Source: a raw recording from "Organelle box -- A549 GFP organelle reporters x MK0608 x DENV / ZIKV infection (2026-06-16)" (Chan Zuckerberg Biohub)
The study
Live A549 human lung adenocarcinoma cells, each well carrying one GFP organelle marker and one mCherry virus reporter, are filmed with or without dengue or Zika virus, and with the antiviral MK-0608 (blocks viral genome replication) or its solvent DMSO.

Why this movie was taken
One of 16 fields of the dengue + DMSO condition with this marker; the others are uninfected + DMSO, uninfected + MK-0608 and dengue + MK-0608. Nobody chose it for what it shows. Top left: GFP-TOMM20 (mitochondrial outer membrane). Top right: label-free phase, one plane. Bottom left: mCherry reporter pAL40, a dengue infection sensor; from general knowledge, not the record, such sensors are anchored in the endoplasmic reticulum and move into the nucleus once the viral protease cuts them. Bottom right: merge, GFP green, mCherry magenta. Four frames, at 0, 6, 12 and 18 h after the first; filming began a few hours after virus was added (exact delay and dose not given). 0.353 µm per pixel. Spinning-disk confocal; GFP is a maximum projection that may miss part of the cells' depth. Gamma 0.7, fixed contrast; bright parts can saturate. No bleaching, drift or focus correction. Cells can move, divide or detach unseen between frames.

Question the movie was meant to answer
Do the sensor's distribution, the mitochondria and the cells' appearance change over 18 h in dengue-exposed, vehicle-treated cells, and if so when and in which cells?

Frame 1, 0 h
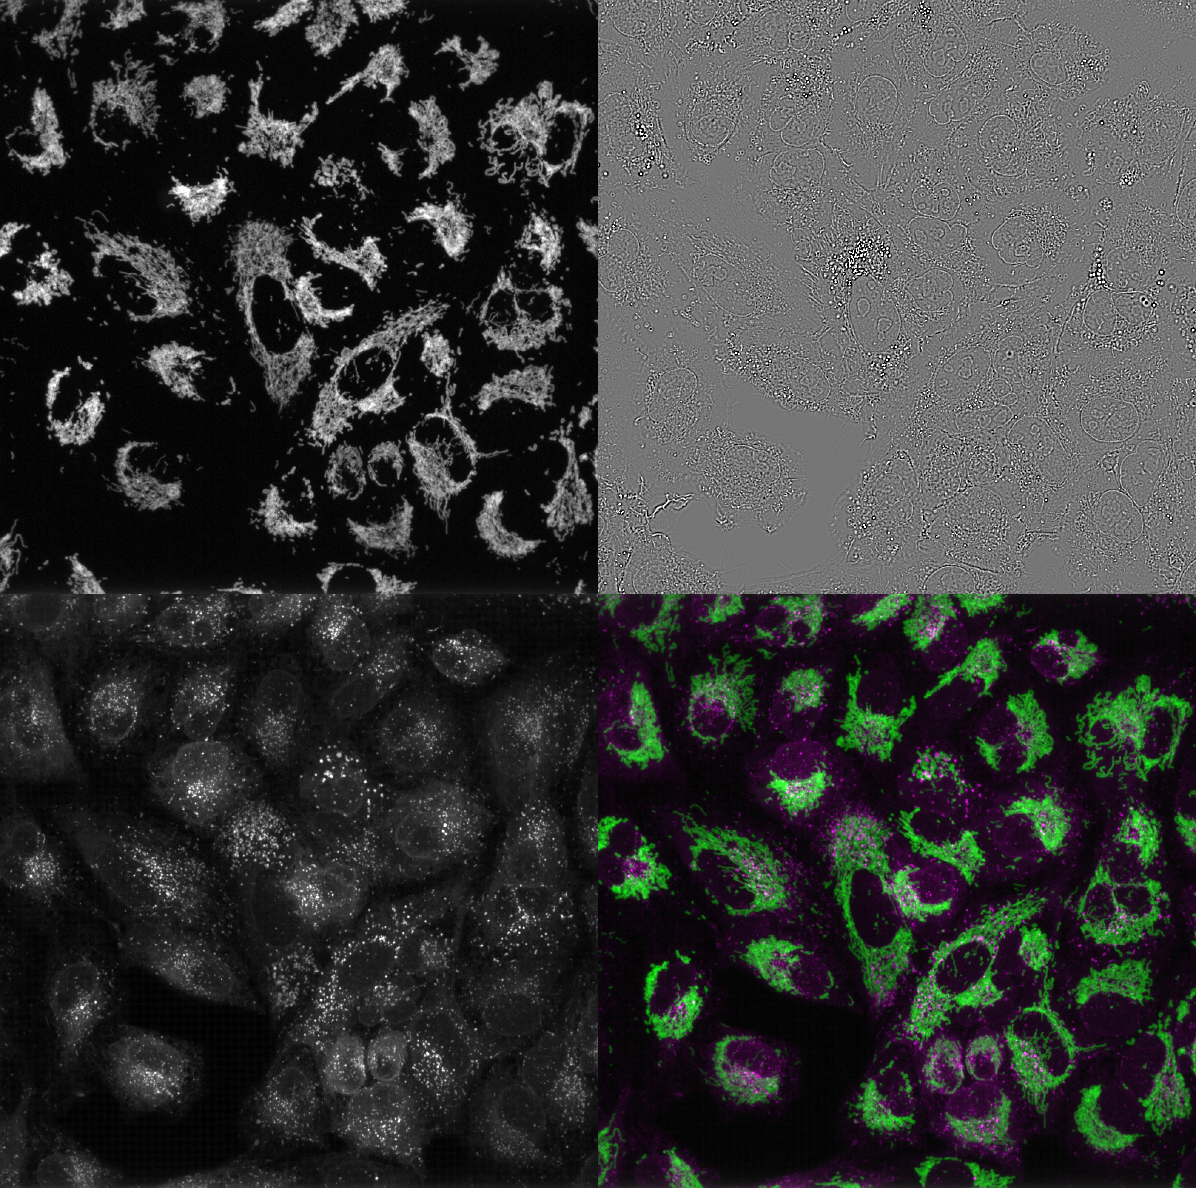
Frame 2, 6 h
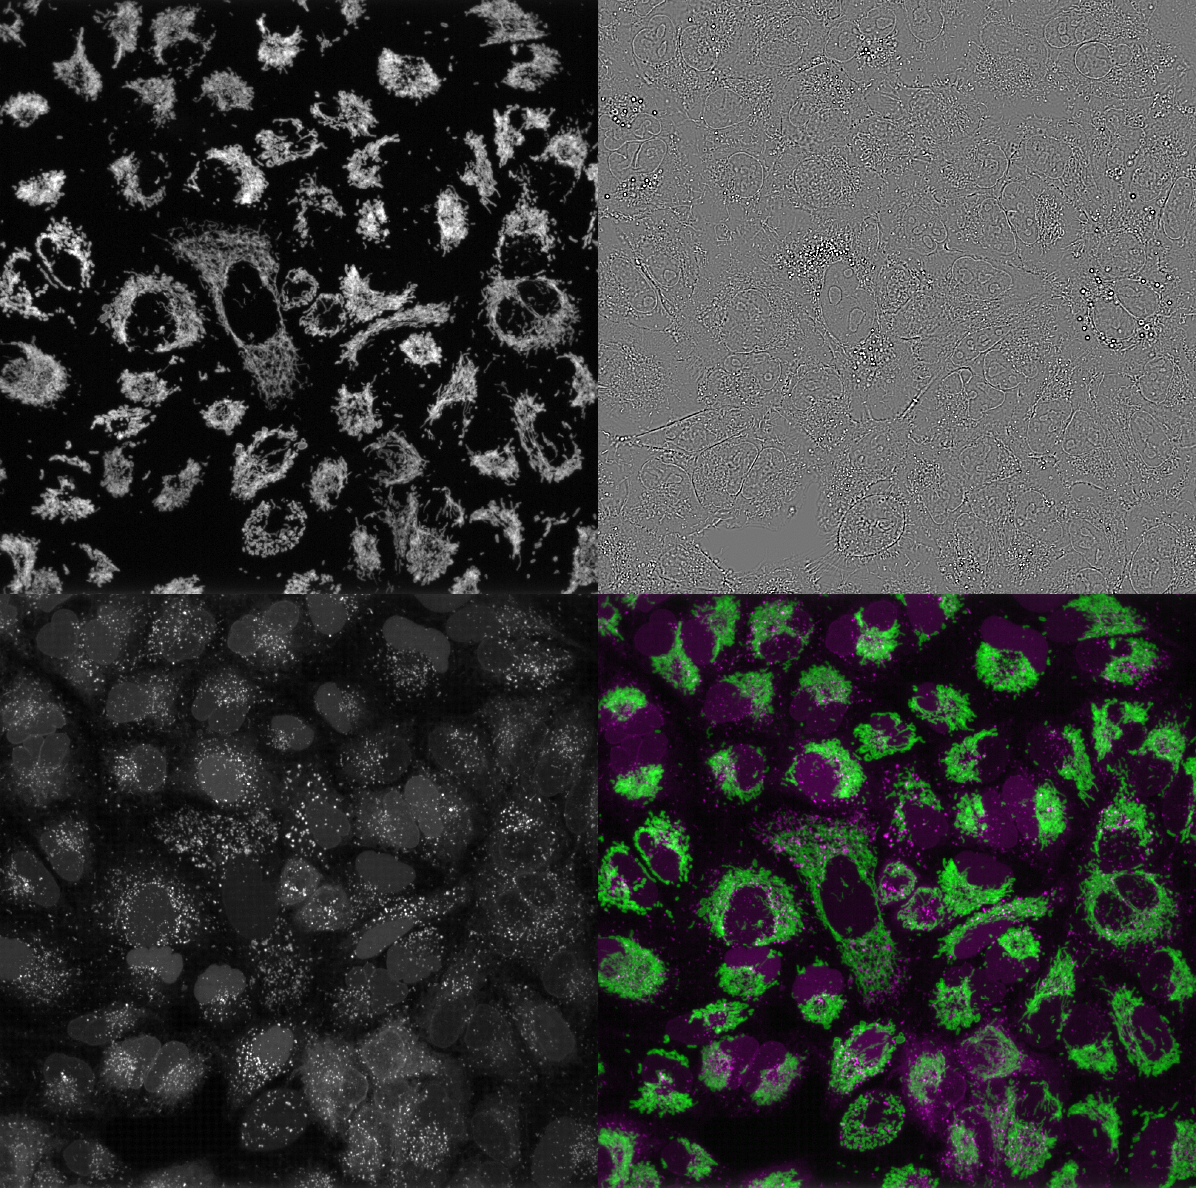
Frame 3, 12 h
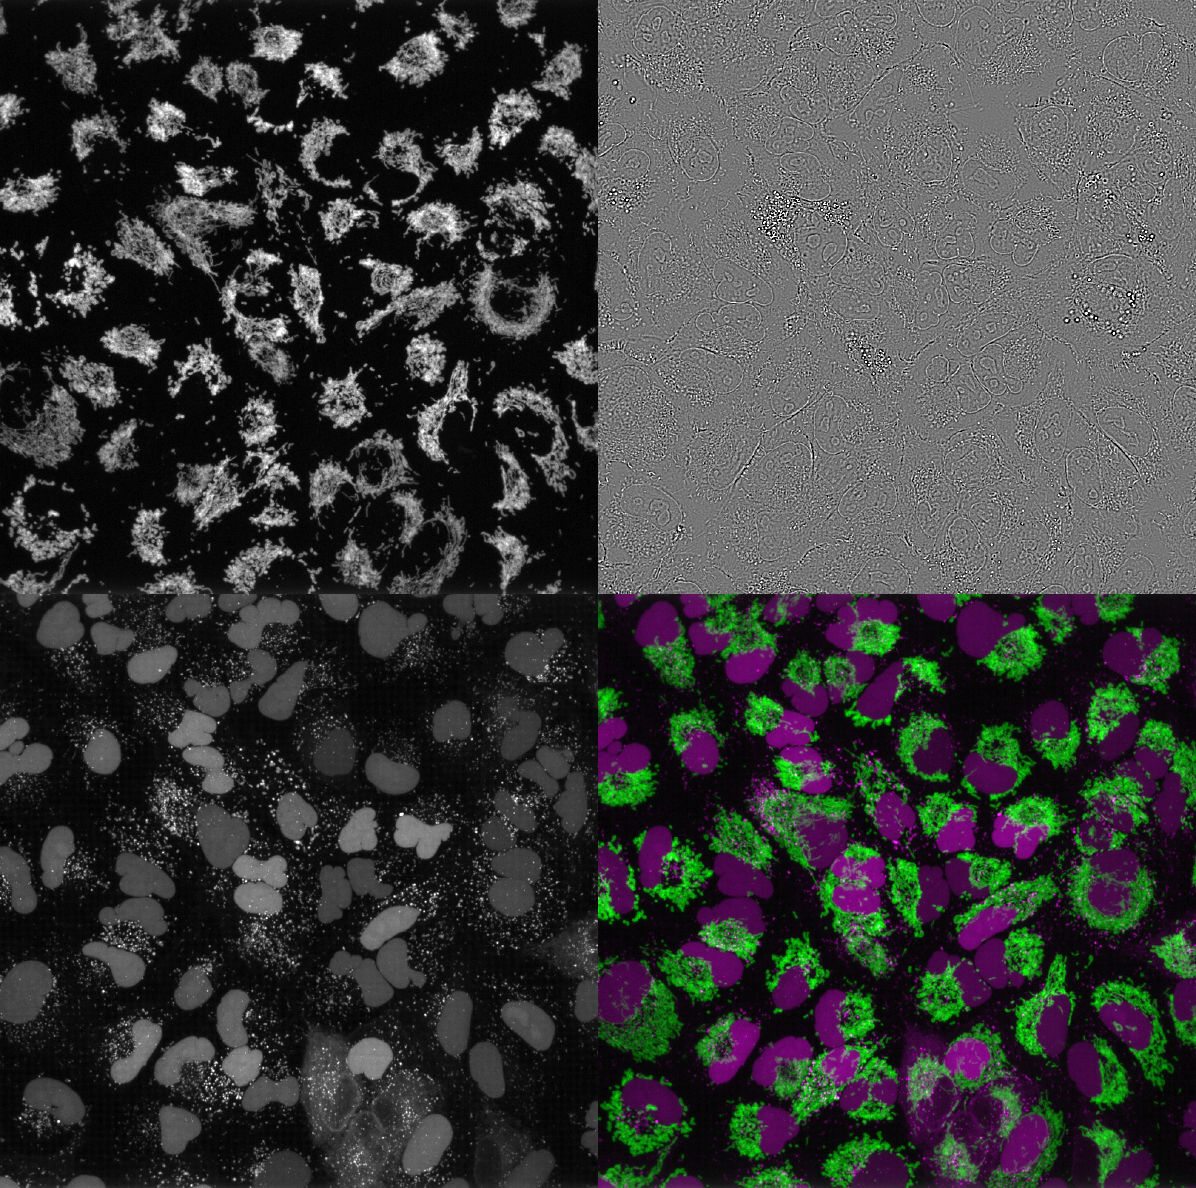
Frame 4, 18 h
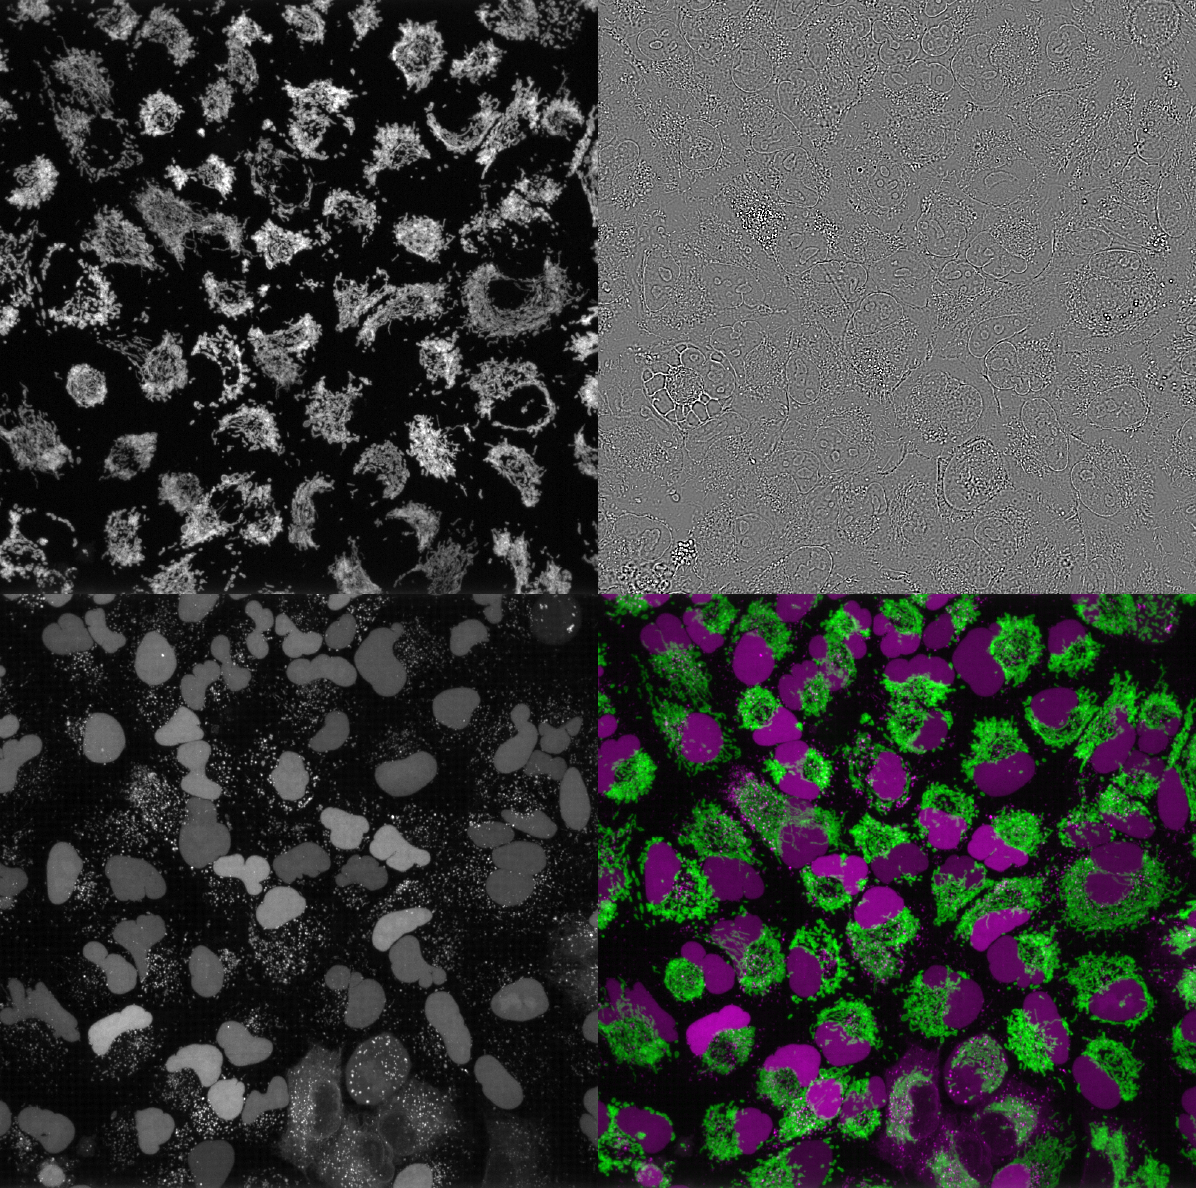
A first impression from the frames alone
A contiguous patch of cells resists sensor cleavage for 18 h among responding neighbours. Nearly every other nucleus has filled by 12 h, yet several touching cells keep a bright cytoplasmic haze and dark nuclei through 18 h. Patchiness this sharp is hard to explain by random late infection when cells in contact have responded. Possible causes are a lineage with poor entry, a strong innate response, an altered sensor, or infection with little protease. Frames show the pattern; the cause is inference.

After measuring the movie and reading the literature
Touching cells stay sensor-negative in dengue-exposed field
In a dengue-exposed field where nearly every cell had tripped its infection sensor by 12 hours, three touching cells still had not by 18 hours; they may be relatives infected late or not at all, but neither their kinship nor their infection could be tested here.

The tests that would settle this cannot be run here: no infection stain, no interferon marker, and no lineage at 6 h spacing. The kinship test that could be run, shared marker levels, gave a mixed answer.

What is seen is solid. Between 6 and 12 h nearly all cells in this field lose their cytoplasmic sensor haze and fill their nuclei. Three touching cells of about 70 objects do not, at 12 or 18 h. The difference has begun by 6 h, when 24 of 34 other nuclei but 1 of 4 patch nuclei exceed their surroundings by 30%; my first version wrongly dismissed that frame. Two other unfilled cells lie elsewhere. The grouping exceeds chance in this field (p=0.003 and 0.02), but the field was chosen for it.

"Resists cleavage" goes further than the data. A touching cell with one of the brightest nuclei at 12 h stands where an unfilled patch cell stood at 6 h. If it is the same cell, the sensor works in this group and one of two probable daughters has responded. Across four dengue-exposed fields of one well, 23 cells are unfilled at 12 h. About 4 fill by 18 h, and in 2 cases a single unfilled cell is followed by an adjacent unfilled pair. Merging possible sister pairs weakens the pooled excess at 18 h to p=0.04-0.11, and outside this field to 0.16-0.25, though merging also costs power.

My best explanation is late or absent infection in neighbouring, probably related cells (about 50%). Against it, none of the three patch cells converts during filming, and shared marker levels are weak evidence of kinship. Patch mitochondria are fairly dim but not distinctive, and neighbours share the marker ratio in 3 of 4 frames of the one uninfected field but in 2 of 5 dengue-exposed fields, this one not included. A heritable delay (about 18%) and slow clearance of abundant sensor (about 15%) remain open; the patch does start among the brightest cells. Interferon protection is untested. Maximum projection, gamma and saturation do not explain dark nuclei beside filled ones in the same frame.

The record has no paper. The nearest study opened follows a similar reporter, with onset near 8 h and half-maximum near 14 h (PMC9640912). Variation between cells and with neighbourhood is known (PMC10374626), and A549 sisters share outcomes under a toxin (PMC6039982). What is left is an adjacent group of unfilled cells in one well. Tracking every 20 min, then staining the same cells for NS3 or envelope, would separate lateness from a shared block.

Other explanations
(a) Heritable partial refractoriness or delay of a clone, about 18%. For: 3 of 3 patch cells unfilled at 18 h, low filling already at 6 h, residual pooled excess. Against: 1 probable sister filled; kinship unproven; excess outside this field is gone after pair merging (p=0.16-0.30).
(b) More sensor than the protease has cleared, about 15%. For: the patch is among the brightest at the start. A check puts the one correctly matched 0 h patch cell at the 96th percentile of haze, and two patch cells at 6 h at the 97th-98th. Against: bright cells in C_2_9 gave very bright nuclei, as did the probable sister; the dim cell at (515,570) is also unfilled.
(c) Chance grouping of independent late cells, about 10%: post hoc p=0.003-0.02 here; not excluded elsewhere.
(d) Local interferon protection, about 5%: cells in contact responded; no marker recorded.
(e) Imaging or display artefact, about 1%: filled and unfilled nuclei lie side by side in one frame. A projection can overlay haze on a nucleus, but that would brighten it, not leave it dark.

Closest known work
Nearest, PMC9640912 (opened at passages): ER-anchored dengue-protease reporter in U2OS cells, MOI 10, every 20 min for 20 h. Same: reporter moves to the nucleus, from about 8 h, half-maximum about 14 h on average (23 infected cells). Differs: the passages read describe no patches or kinship of non-responders. Left as new: only the observation that unfilled cells can be adjacent.
PMC10374626 (opened at passages): HSV-1 single-cell variation; cites cell cycle, size and neighbourhood as known sources. Differs: fixed cells, other virus, no lineage.
PMC6039982 (opened at passages): A549 sisters tend to share death type under a toxin. Differs: toxin, not virus.
PMC13307960 (opening only): heritable innate-response gene states in macrophage clones; a lead for rival (a).
PMC5697845 (opening only): NS3-protease translocation biosensor.
PMC9682998 (opening only): interferon protects A549 bystanders, other viruses; a lead for rival (d).

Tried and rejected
- My first version said the contrast exists only at 12 and 18 h; the 6 h measurement refutes that.
- My first version used dim GFP as evidence of a clone; the field-wide ranks and a check make it weak.
- Haze of the patch at 6 h (115-158) is not unique: one responding neighbour has 148 and a distant cell 151.
- In the territory ranks, both 0 h daughters and one 6 h cell were matched to objects 32-59 px away, so those ranks are not used.
- The filled-nucleus count also picks up 4-10 objects per frame in uninfected A2, without a clear rise at either threshold.
- Phase correlation gave no usable drift estimate.
- The rounded cell at 18 h was not counted: its integrated signal (394k against 550k for the bright nucleus at 12 h) fits a responder entering mitosis, but identity is uncertain.
- Non-responders were marked by eye and pairs merged by distance (under 60 px), so p values are approximate. Four listed movies were not opened (limit of five).

